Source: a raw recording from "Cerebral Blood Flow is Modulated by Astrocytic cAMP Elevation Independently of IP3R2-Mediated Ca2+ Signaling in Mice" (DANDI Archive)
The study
The authors ask whether a rise in cAMP inside mouse cortical astrocytes, which wrap the brain's vessels, changes vessel diameter, and whether this needs calcium release through the IP3 receptor type 2 (IP3R2). Astrocytes express bPAC, a bacterial enzyme that makes cAMP under blue light, delivered by AAV.

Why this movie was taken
It is one of many recordings with different blue-light pulses, in bPAC and control mice; it was not chosen for what it shows. Male, 11 weeks, ketamine-xylazine anaesthesia; the strain field names an Itpr2 mutant line, but whether this animal is a knockout is unsure. Somatosensory cortex from above, one-photon macroscope. Albumin-mScarlet labels blood plasma; neither cAMP nor calcium is shown. Left: fluorescence. Right: smoothed change from the first 18 s (grey none, white brighter, black dimmer; -5% to +5%). Bright lines on both walls mean widening, dark lines narrowing, one of each movement. Blue light 18.9-19.1 s; its leak may dim all vessels. Clip 0-119.2 s, 150 frames 0.8 s apart, each averaging 4 raw frames, an excerpt of a longer recording. Sideways shifts corrected, broad brightness changes divided out. Scale not recorded.

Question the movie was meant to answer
Do surface vessels change in diameter or brightness after a brief blue-light pulse, and if so which, when and in what direction?

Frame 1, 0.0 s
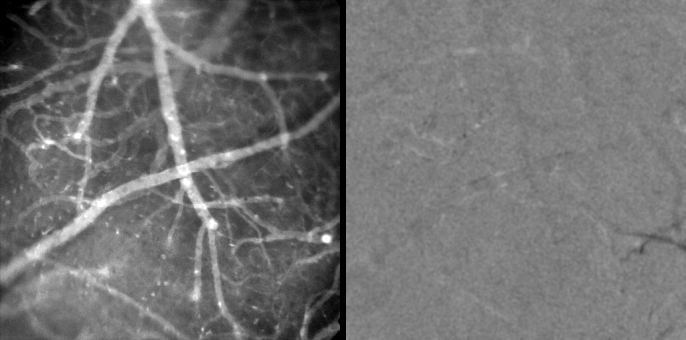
The pial vessels on the somatosensory cortex are at rest, about 19 s before the light pulse. Albumin-mScarlet fills their plasma and outlines a branching tree, a broad vessel crossing it obliquely, and finer branches. Some trunks end abruptly at bright spots, probably where they dive into or rise from the cortex. Arteries and veins cannot be assigned securely from this frame.

Smooth muscle rings the arteries and sets their diameter: its calcium drives contraction, while falling calcium or rising cAMP within the muscle itself relaxes it. Astrocytes, unseen here, sheathe the brain's vessels with endfeet and can release signals that dilate or constrict them. Blue light should make bPAC produce cAMP inside the astrocytes, if this animal expresses it, testing whether that signal reaches the muscle and whether IP3R2 calcium release is needed.

Most vessels sit at their baseline average, since the change map is nearly flat, with only faint streaks along the oblique vessel and small left-hand branches. The exception is a small branch near the right edge, darker than its own 18 s mean. It probably holds less plasma or is slightly narrower now, through spontaneous vasomotion or uneven red-cell flow; a slight focus change is also possible. Resting vessels therefore already fluctuate, and any light response must exceed that.

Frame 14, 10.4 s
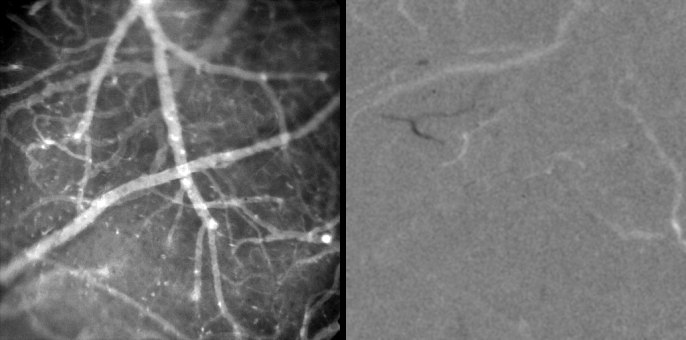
The plasma content of small pial branches is fluctuating spontaneously, still more than 8 s before the blue light, so neither bPAC nor astrocyte cAMP can be the cause. One fine left-hand branch brightens sharply at 1.6 s, has lost that signal by 3.2 s, then stays below its baseline from 4.8 s on. The branch meeting it is slightly dark at 1.6 s, but brighter than baseline at 4.8 and 10.4 s.

These signals fill whole lumens, without paired wall lines, so they probably report a changing ratio of plasma to red cells, not a change in diameter. Red cells carry no albumin label and split unevenly at junctions, which could explain the opposite signs. The faint, broad vessel above flips from dim at 8.8 s to bright at 10.4 s; it may be a vein collecting such mixed streams.

The branch near the right edge has lost its initial dimming and now brightens in part, favouring plasma fluctuation over lasting narrowing; opposite changes in neighbours also argue against a focus shift. The main bright trunks hold steady.

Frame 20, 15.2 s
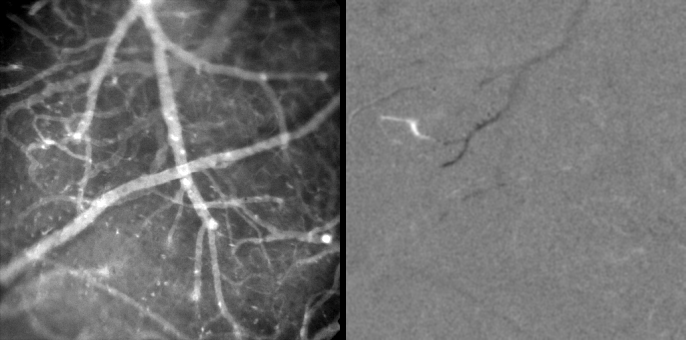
Packets of blood with different plasma-to-red-cell ratios are probably passing through the small pial vessels, still about 4 s before the light pulse. The fine left-hand branch loses more albumin signal until about 13.6 s as the deficit spreads along its connections, then reverses to strongly bright between 14.4 and 15.2 s. Its neighbour, bright until 13.6 s, fades and turns dark over the same interval.

Such a reversal within 0.8 s is too abrupt for typical smooth-muscle vasomotion, and neither vessel shows paired wall lines. Red cells redistributing at an upstream junction fit better. The neighbour's brightening extends from its fine end toward a wider vessel between 10.4 and 12.0 s, hinting at converging, venule-like flow, though sampling is coarse. In the right-edge branch, brightness and then dimming reach its far end last, again like a travelling packet.

The main trunks stay flat, so their baseline diameter appears stable.

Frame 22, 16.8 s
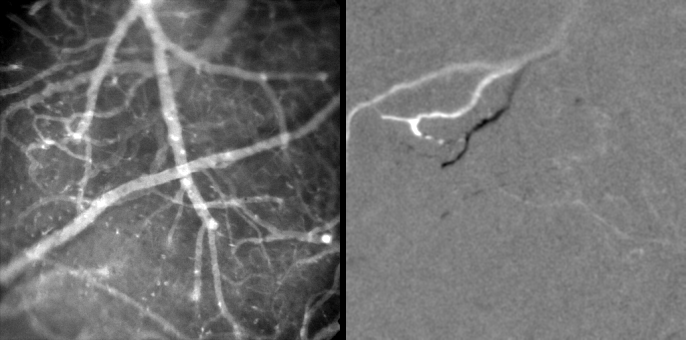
A plasma-rich packet of blood is probably leaving the fine left-hand branch and draining into a wider collecting vessel, still about 2 s before the light pulse. The albumin signal, confined to the fine branch at 15.2 s, fills the winding vessel beyond it by 16.0 s and reaches the broad, faint vessel by 16.8 s. The dark neighbour darkens further, probably carrying more red cells and less plasma.

Where the two meet, brighter and darker streams run side by side. Converging venules often keep such streams unmixed, so this strengthens the earlier guess that the broad vessel is a vein. That opposite-signed pair should not be read as wall movement.

The long upper branch flips from faintly dark to bright along its whole visible length between 16.0 and 16.8 s, too fast to tell its flow direction here. A fine vessel below the oblique one also brightens faintly. The main trunks show no paired wall lines, so their diameter still appears steady.

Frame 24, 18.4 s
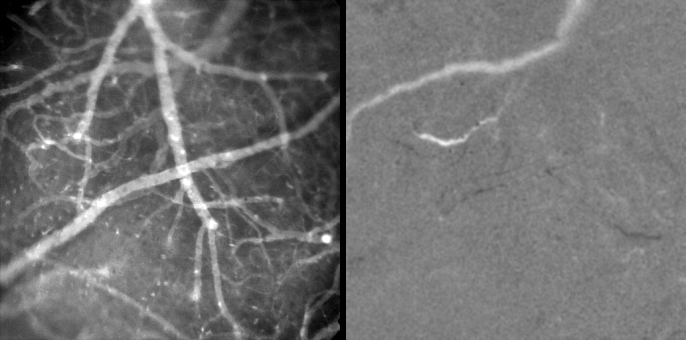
The plasma-rich packet has probably moved through a fine cross-connection into the neighbouring vessel, in the last moments before the light pulse. By 17.6 s the albumin signal is fading from the winding vessel but strong in the short stub at its junction. By 18.4 s it has left the stub, fills the fine connection and reaches the neighbour, whose dark signal has gone. This direct link supports uneven splitting of red cells between two routes as the source of their opposite signs.

The broad vessel stays bright after the winding vessel returns to baseline, and the long upper branch is bright too. My earlier note gave the fine branch too much credit: the upper branch now appears to supply most of the plasma-rich blood.

A small right-hand branch dims slightly. The main trunks show only faint, uneven streaks along the oblique vessel, within the flicker. Their diameter therefore still appears steady, and lumen-filling changes of this kind cannot alone mark a cAMP response.

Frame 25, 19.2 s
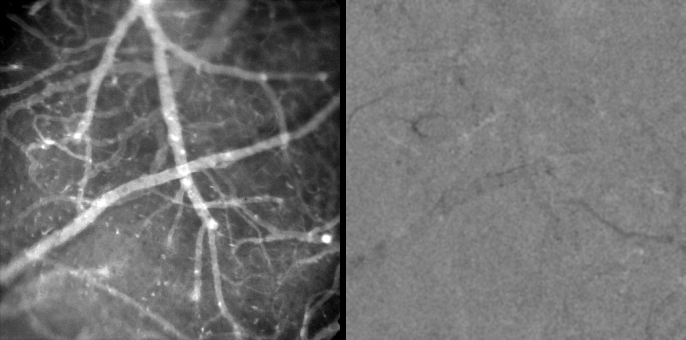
The blue light has just been delivered within this interval, but the vessels show no clear response yet. If this mouse expresses bPAC, its astrocytes should only now be starting to make cAMP, and any signal would still have to reach smooth muscle.

The largest change is probably the plasma-rich packet washing out: the long upper branch, the broad vessel and the fine cross-connection return almost to baseline by 19.2 s. This coincides with the pulse, yet the same upper route filled just as abruptly before any light, so spontaneous clearance is sufficient. Light leak alone is unlikely, because the main trunks do not dim comparably.

Along the oblique vessel, faint dark streaks, strongest near its upper wall, were already present at 18.4 s and cannot be called constriction. In the small right-hand branch the dim line now extends further both ways, probably as red-cell-rich blood fills it, though slight narrowing is possible.

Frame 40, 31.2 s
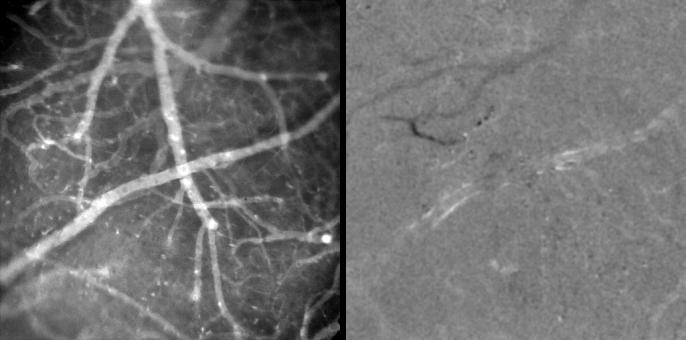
The oblique vessel first narrows slightly around its crossing with the main trunk, then widens on both sides of it. The faint streaks at 18.4-19.2 s do not belong to this: the vessel is back at its baseline width by about 21 s. Dark lines then form along both walls from 23.2 s and are strongest near 27 s, where narrowing is about 4% beside the crossing but averages only 1.4% along the vessel, barely more than its resting fluctuation of about 1%. Bright signal appears just beyond the crossing at 28.8 s, and by 31.2 s both walls have moved outward, widening the vessel by 2-3% on average, while the middle stays near baseline.

Its smooth muscle probably relaxed, which makes this vessel likely an artery; the flat main trunk may be a vein. Widening that starts about 10 s after light leaves time for bPAC-made cAMP in astrocytes to signal to muscle, and it exceeds anything the vessel did at rest, but slow spontaneous vasomotion fits too.

The winding left-hand vessel darkens, recovers and darkens again, while the small right-hand branch passes from dark to bright to baseline. These lumen-filling swings still suggest red-cell packets.

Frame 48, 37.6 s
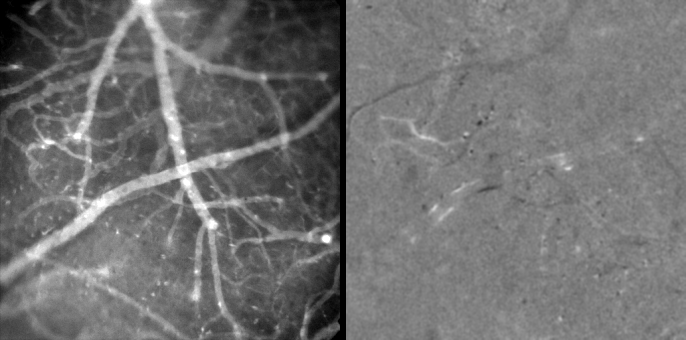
The oblique vessel's dilation peaks and then recedes, so its smooth muscle probably relaxed briefly and is regaining tone. The paired wall lines lengthen and strengthen to about 33.6-34.4 s, roughly 15 s after the light, then shrink to short fragments by 37.6 s. A dark line appears on the lower wall beside the crossing at 36.8 s and sharpens. This may be local renewed narrowing, though with the upper wall still partly bright nearby, a slight sideways shift is possible.

Narrowing, widening and partial return within about 15 s fits slow vasomotion, common in arteries elsewhere. A transient astrocyte cAMP effect could look similar; one cycle cannot separate them. The main trunk still shows no clear wall lines.

Plasma packets continue independently: the long upper branch is bright at 33.6 s but dark again at 34.4 s, while the winding vessel loses its deficit gradually, then turns bright between 36.8 and 37.6 s.

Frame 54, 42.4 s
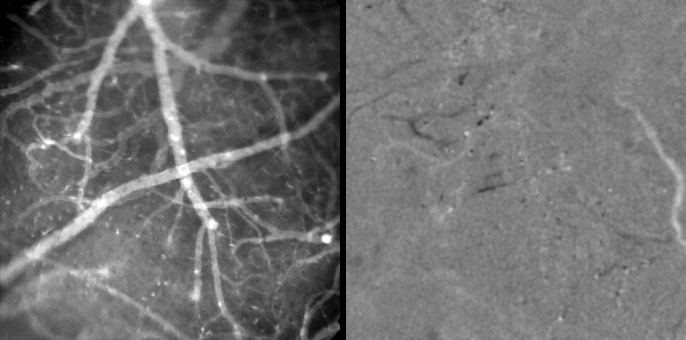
The oblique vessel's dilation has largely ended, and one short segment beside the crossing now probably narrows below its baseline as smooth muscle regains tone. The bright wall lines shrink to faint remnants, while the lower dark line persists and a weaker dark line joins it on the opposite side by 42.4 s. That pairing makes the sideways shift I suggested less likely. Narrowing before and after the widening favours slow vasomotion, although recovery from a brief astrocyte cAMP signal remains possible.

The winding left-hand vessel passes another plasma-rich packet: albumin signal peaks at 38.4-39.2 s, then clears from its far end toward the junction, followed by a dark, probably red-cell-rich stretch. Its neighbour changes oppositely, from dark to faintly bright, again fitting uneven red-cell splitting.

A long, faint right-hand vessel brightens along most of its lumen between 40.8 and 41.6 s. Without paired wall lines, plasma enrichment fits better than dilation, and its late timing alone does not tie it to the light.

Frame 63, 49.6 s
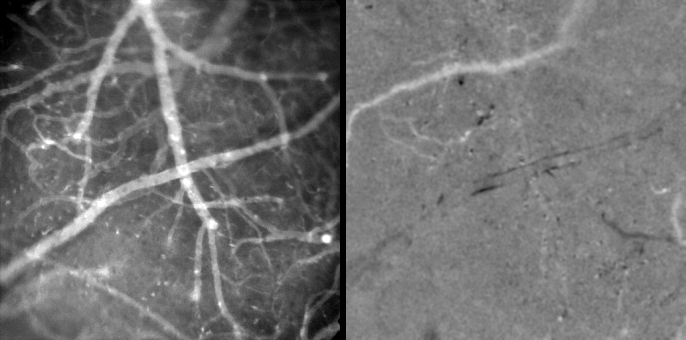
The oblique vessel is narrowing again, now along most of its length, so its smooth muscle has probably regained tone past its starting level. Until about 45 s only the segment beside the crossing was clearly narrow; from 46.4 s the dark wall lines spread, and by 49.6 s the vessel is on average just over 3% narrower than at rest, about three times its resting fluctuation, and 8-10% narrower beside the crossing. Both walls have moved inward by similar amounts, so this is narrowing and not a sideways shift. It is already larger than the faint narrowing near 27 s, so the two do not look like equal troughs of one regular oscillation. Irregular vasomotion or an undershoot after a brief cAMP effect both remain possible.

Plasma packets recur independently. The long upper branch goes from faintly dark to strongly bright between 48.0 and 49.6 s, together with the broad vessel, repeating its pre-light behaviour. The long right-hand vessel clears toward its lower end by 43.2 s, refills by 48.0 s and clears the same way, suggesting flow in that direction. The main trunks show no clear diameter change.

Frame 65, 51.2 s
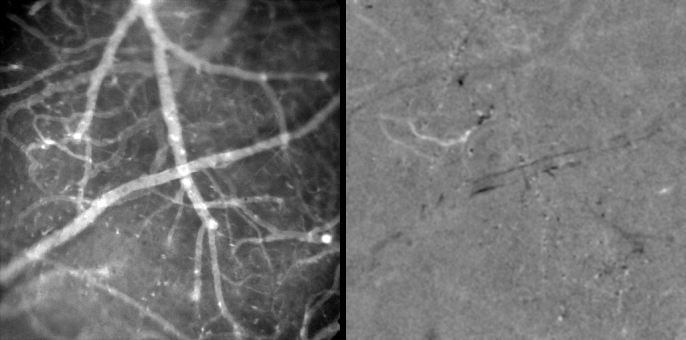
A plasma-rich packet has probably washed out of the long upper branch, while the oblique vessel's smooth muscle holds its narrowing. The upper branch's albumin signal is strong at 49.6 s, near baseline along its whole length by 50.4 s, and slightly dark by 51.2 s, with no paired wall lines. So fast a loss fits red-cell-rich blood replacing plasma better than constriction; the sampling is too coarse to give flow direction.

Below it, a fine arched vessel gains plasma: its two ends are bright first, the stretch between fills by 50.4 s, and it stays bright at 51.2 s. The small right-hand branch loses most of its deficit as the bright vessel beside it clears. These mixed signs argue against a shared, light-driven change.

The oblique vessel's dark wall lines persist near the crossing but look slightly weaker farther along the upper wall, perhaps the first easing of tone, though still within flicker.

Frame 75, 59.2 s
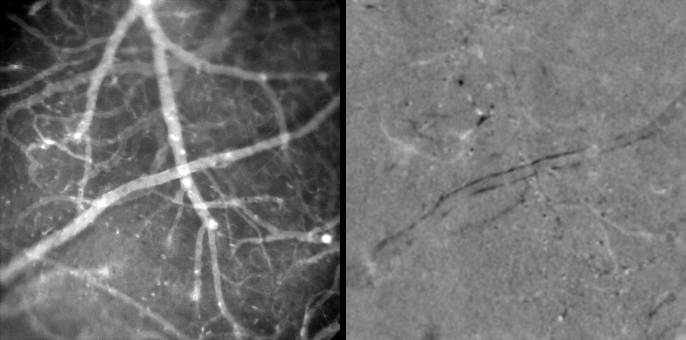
The oblique vessel constricts further along nearly its whole length, so its smooth muscle is probably gaining tone about 40 s after the light. The easing at 51.2 s did not last: the vessel recovers only to about 2.4% below its resting width near 53 s, then tightens to about 4.5% below by 57 s, when the upper dark line runs most of the visible vessel. The lower wall's line is conspicuous only near the crossing, yet that wall has moved inward almost as far as the upper one, so this is narrowing and not displacement. It is deeper and longer than the slight narrowing near 27 s, which weakens a regular vasomotor cycle. Irregular vasomotion, an undershoot and a late astrocyte-driven constriction all remain possible.

The fine arched vessel's plasma packet peaks at 53.6 s and clears from its far left end, dark by 56.8 s, while the end nearer the junction stays bright, suggesting flow that way. A joining branch brightens as that arm darkens, again fitting uneven red-cell splitting. The main trunks remain without clear paired wall lines.

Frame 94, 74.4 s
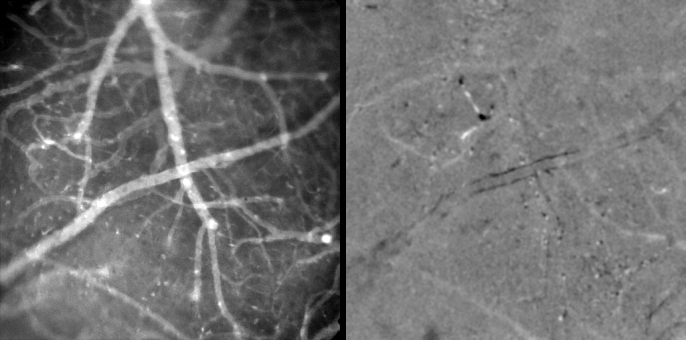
The oblique vessel's smooth muscle relaxes briefly and then holds its raised tone along most of the vessel. Narrowing eases to about 2% near 62 s, but by 65 s it is back above 3% and stays at about 3-3.6% to 74.4 s, with some three quarters of the length still narrow. The dark wall lines look shorter because farther stretches have narrowed less than the segments flanking the crossing, where narrowing stays strongest and the two walls' lines become nearly equal by 74.4 s. That pairing makes a sideways shift unlikely. Tone is therefore raised all along the artery but most beside the crossing, where it has been raised since about 42 s. A sustained plateau weakens a regular oscillation; slow drift in tone, irregular vasomotion and a delayed astrocyte effect all remain possible.

Between the main trunks, a fine vessel keeps bright and dark stretches in nearly fixed places, a pattern that has been building since about 30 s, and the bright part lengthens by 74.4 s. Red cells have probably stalled or slowed there, with plasma between them, unlike the travelling packets elsewhere. The long upper branch again turns faintly plasma-rich at 74.4 s.

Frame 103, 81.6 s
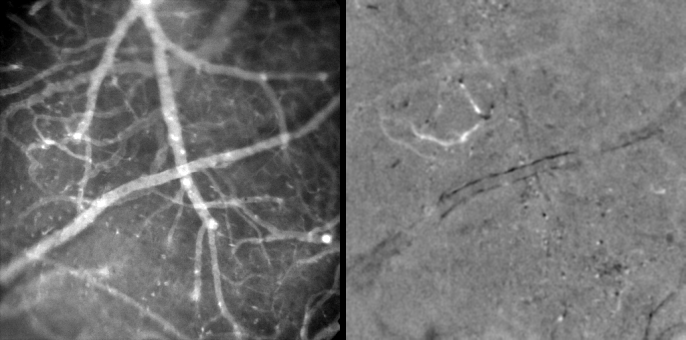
The oblique vessel's smooth muscle probably contracts further, more than 60 s after the light. Narrowing stays near 3% until about 79 s, then deepens to just over 4% by 81.6 s as the paired dark wall lines lengthen from the crossing toward the vessel's broader end; both walls have moved inward equally. A weaker dark stretch lies on the other side of the crossing. This is a further step on tone that was already raised, and not a new start from baseline. Such uneven steps fit irregular slow vasomotion better than one recovering cAMP response, but do not exclude a late effect. The central trunk shows faint, uneven dark streaks, too weak to call narrowing.

The winding left-hand vessel passes red-cell-rich blood, dark until about 78 s, then turns strongly bright with plasma between 80.0 and 81.6 s. The long upper branch brightens separately and briefly at 80.0 s.

In the fine vessel between the trunks, the dark clump shrinks abruptly between 75.2 and 76.8 s and the bright stretch then lengthens. Some slowed red cells probably broke loose, so the blockage is partial rather than fixed.

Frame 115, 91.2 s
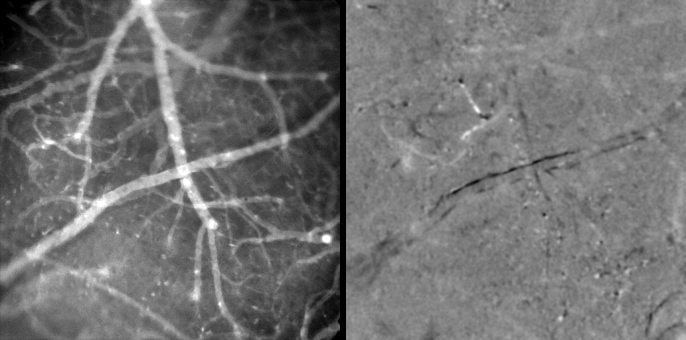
The oblique vessel reaches its narrowest so far, about 6% below its resting width near 86-87 s, so its smooth muscle probably peaks in tone nearly 70 s after the light and then starts to ease. The trough comes at nearly the same moment along the vessel, and both walls move inward by the same amount, so a sideways shift does not explain it even though the upper wall's dark line looks stronger. By 91.2 s narrowing has eased to just under 5%. A change shared by the whole vessel points to a signal or rhythm acting along the artery, on top of the stronger local tone beside the crossing. A late cAMP effect, vasomotion and drifting tone all remain possible. The central trunk changes by only 1-2%, too little to call narrowing.

The winding left-hand vessel alternates between plasma-rich and red-cell-rich blood about every 6 s: bright at 81.6 s, dark at 84.8 s, strongly bright at 88.0 s, slightly dark by 91.2 s. Both dark and bright packets advance from its far end toward the junction, supporting flow that way. Its neighbour receives plasma mainly while the winding vessel is dark.

The fine vessel between the trunks keeps its pattern, so its blood is probably still slow or stalled.

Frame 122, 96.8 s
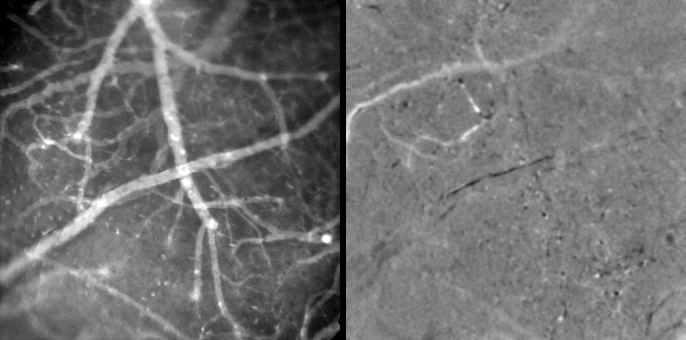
The oblique vessel's constriction eases, so its smooth muscle probably relaxes partly along its length, nearly 80 s after the light. Narrowing falls from about 5% at 91.2 s to 2% by 96.8 s; the side beyond the crossing is almost at baseline, while the segments beside the crossing and the vessel's broad end stay 3-5% narrower. Only one dark upper line remains obvious, but both walls have moved outward together from their narrowest positions, so this is real partial relaxation. The recovery is incomplete. This repeated waxing and waning favours irregular vasomotion, without excluding a late cAMP effect. The central trunk's faint streaks also fade, supporting no lasting narrowing.

The long upper branch fills with plasma-rich blood: albumin signal appears at its far left end at 95.2 s, extends inward at 96.0 s, and fills it and a short side branch by 96.8 s. This suggests flow toward the broad vessel, strengthening the view that it is a vein.

The winding vessel carries red-cell-rich blood until about 95 s, then turns bright by 96.0 s, about 8 s after its last bright phase, so my 6 s rhythm was too regular.

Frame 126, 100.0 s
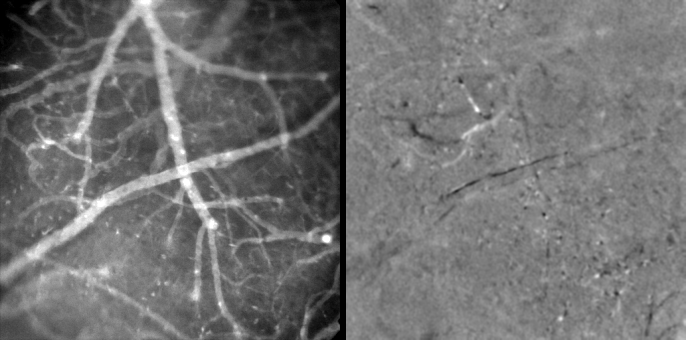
A plasma-rich packet has probably passed right through the long upper branch into the broad vessel. Albumin signal extends along the whole route by 97.6 s, has largely cleared from the branch by 98.4 s while a faint remnant lingers in the broad vessel, and is almost gone by 99.2 s. This front-then-tail order supports flow toward the broad vessel, and hence its identity as a vein.

The winding vessel switches back to red-cell-rich blood: it returns to baseline at 97.6 s, then darkens from its far end toward the junction by 100.0 s. Its neighbour's plasma signal lengthens toward the junction meanwhile, probably keeping the shared outlet bright through a separate stream. The fine vessel between the trunks keeps its fixed pattern.

The oblique vessel's smooth muscle probably holds its tone beside the crossing. Faint dark lines reappear beyond it by 100.0 s, suggesting slight renewed narrowing about 80 s after the light, although they remain weak and uneven.

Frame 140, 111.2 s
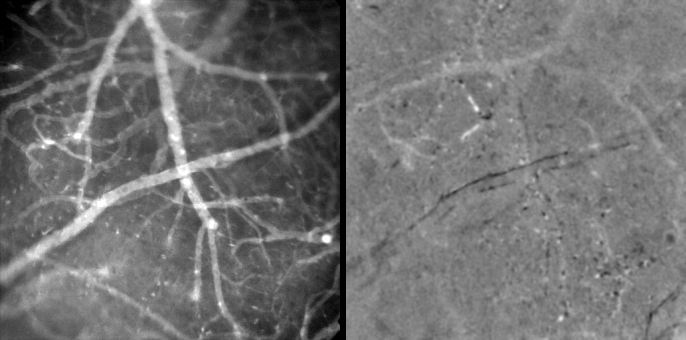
The oblique vessel narrows twice more, more than 80 s after the light, so its wall muscle is probably still shifting tone irregularly. Narrowing deepens to nearly 4% by about 104 s, eases to about 2.6% near 107 s, and is back to about 3.5% by 111.2 s, when the upper dark line continues toward the broader end and the lower wall darkens beyond the crossing. Such small reversals every few seconds still favour irregular vasomotion over one delayed cAMP response.

A bright spot strengthens by the oblique vessel's upper wall from 102.4 s and persists, though weakening, with a short tail toward the crossing; a fine branch beside it also brightens at 104.0 and 111.2 s. Plasma draining in from that branch would suit a vein, but a vessel whose own diameter changes by several percent, while the trunk's does not, is more likely an artery. A fine draining vessel passing over or under it is therefore likelier.

Plasma also fills the long right-hand vessel by 104.0 s, clears from its upper end first by 105.6 s, and begins refilling there by 111.2 s, supporting flow toward the lower end. The long upper branch fills twice, around 107.2 and 111.2 s, with clearance between.

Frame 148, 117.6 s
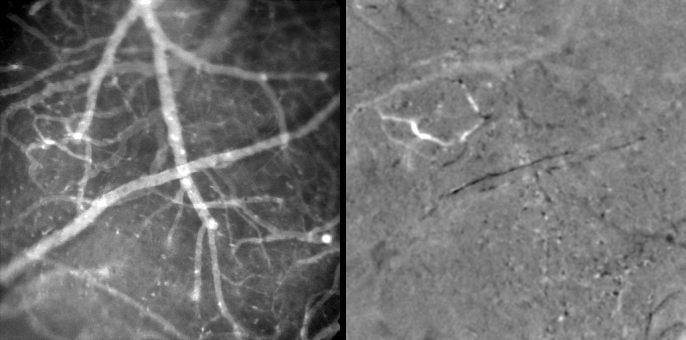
The oblique vessel partly relaxes again toward its broader end but stays narrowed beside the crossing, nearly 100 s after the light, so local wall tone probably remains raised. Its dark wall lines shorten by 113.6 s and then change little; the upper one dominates, with a weaker, patchy partner below. The brief widening around 34 s never returned. Without a longer baseline or a control, irregular vasomotion cannot be separated from a slow cAMP effect or a gradual drift in tone under anaesthesia. The main trunks show no convincing diameter change.

The winding vessel carries red-cell-rich blood at 113.6-115.2 s, passes near baseline at 116.8 s, then fills strongly with plasma by 117.6 s. The neighbouring stretch at their junction does the opposite, bright and then dark, again fitting uneven red-cell splitting. The long upper branch and broad vessel refill by 117.6 s, while the right-hand vessel's packet, bright farther down at 112.0 s, has cleared by 113.6 s. Such swings began before the light, so they are not evidence of a light response.

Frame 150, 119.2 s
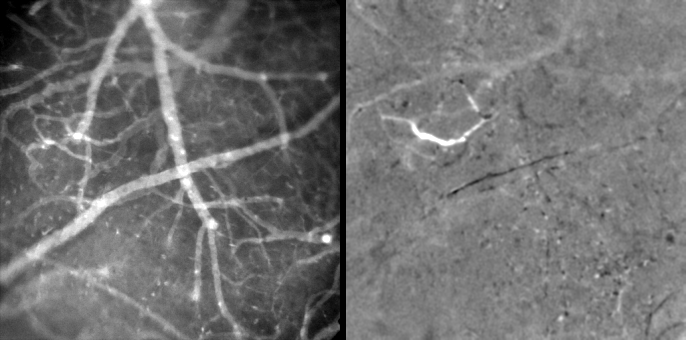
Plasma-rich blood probably completes its passage along the winding vessel, while the oblique vessel's wall tone stays raised near the crossing, 100 s after the light. The albumin signal, weaker in the lower bend at 117.6 s, becomes continuous to the junction by 118.4 s and stays strong at 119.2 s, again supporting flow toward the junction. The long upper branch fades and refills within 1.6 s, so packets here can follow each other in under two seconds.

The oblique vessel is still about 2% narrower on average and about 7% narrower beside the crossing. Its upper dark line persists while its lower partner is faint, but both walls remain inside their resting positions, so incomplete recovery fits better than a shift.

Overall, this vessel widened by about 3% some 10-18 s after the light, then from about 46 s narrowed along most of its length, most deeply, by about 6%, near 87 s; the main trunks did not clearly change. Both phases exceed the roughly 1% fluctuation before the light. That timing permits an astrocyte cAMP effect, but the irregular later waxing and waning and an 18 s baseline leave slow vasomotion or drifting tone possible. IP3R2's role cannot be judged here.

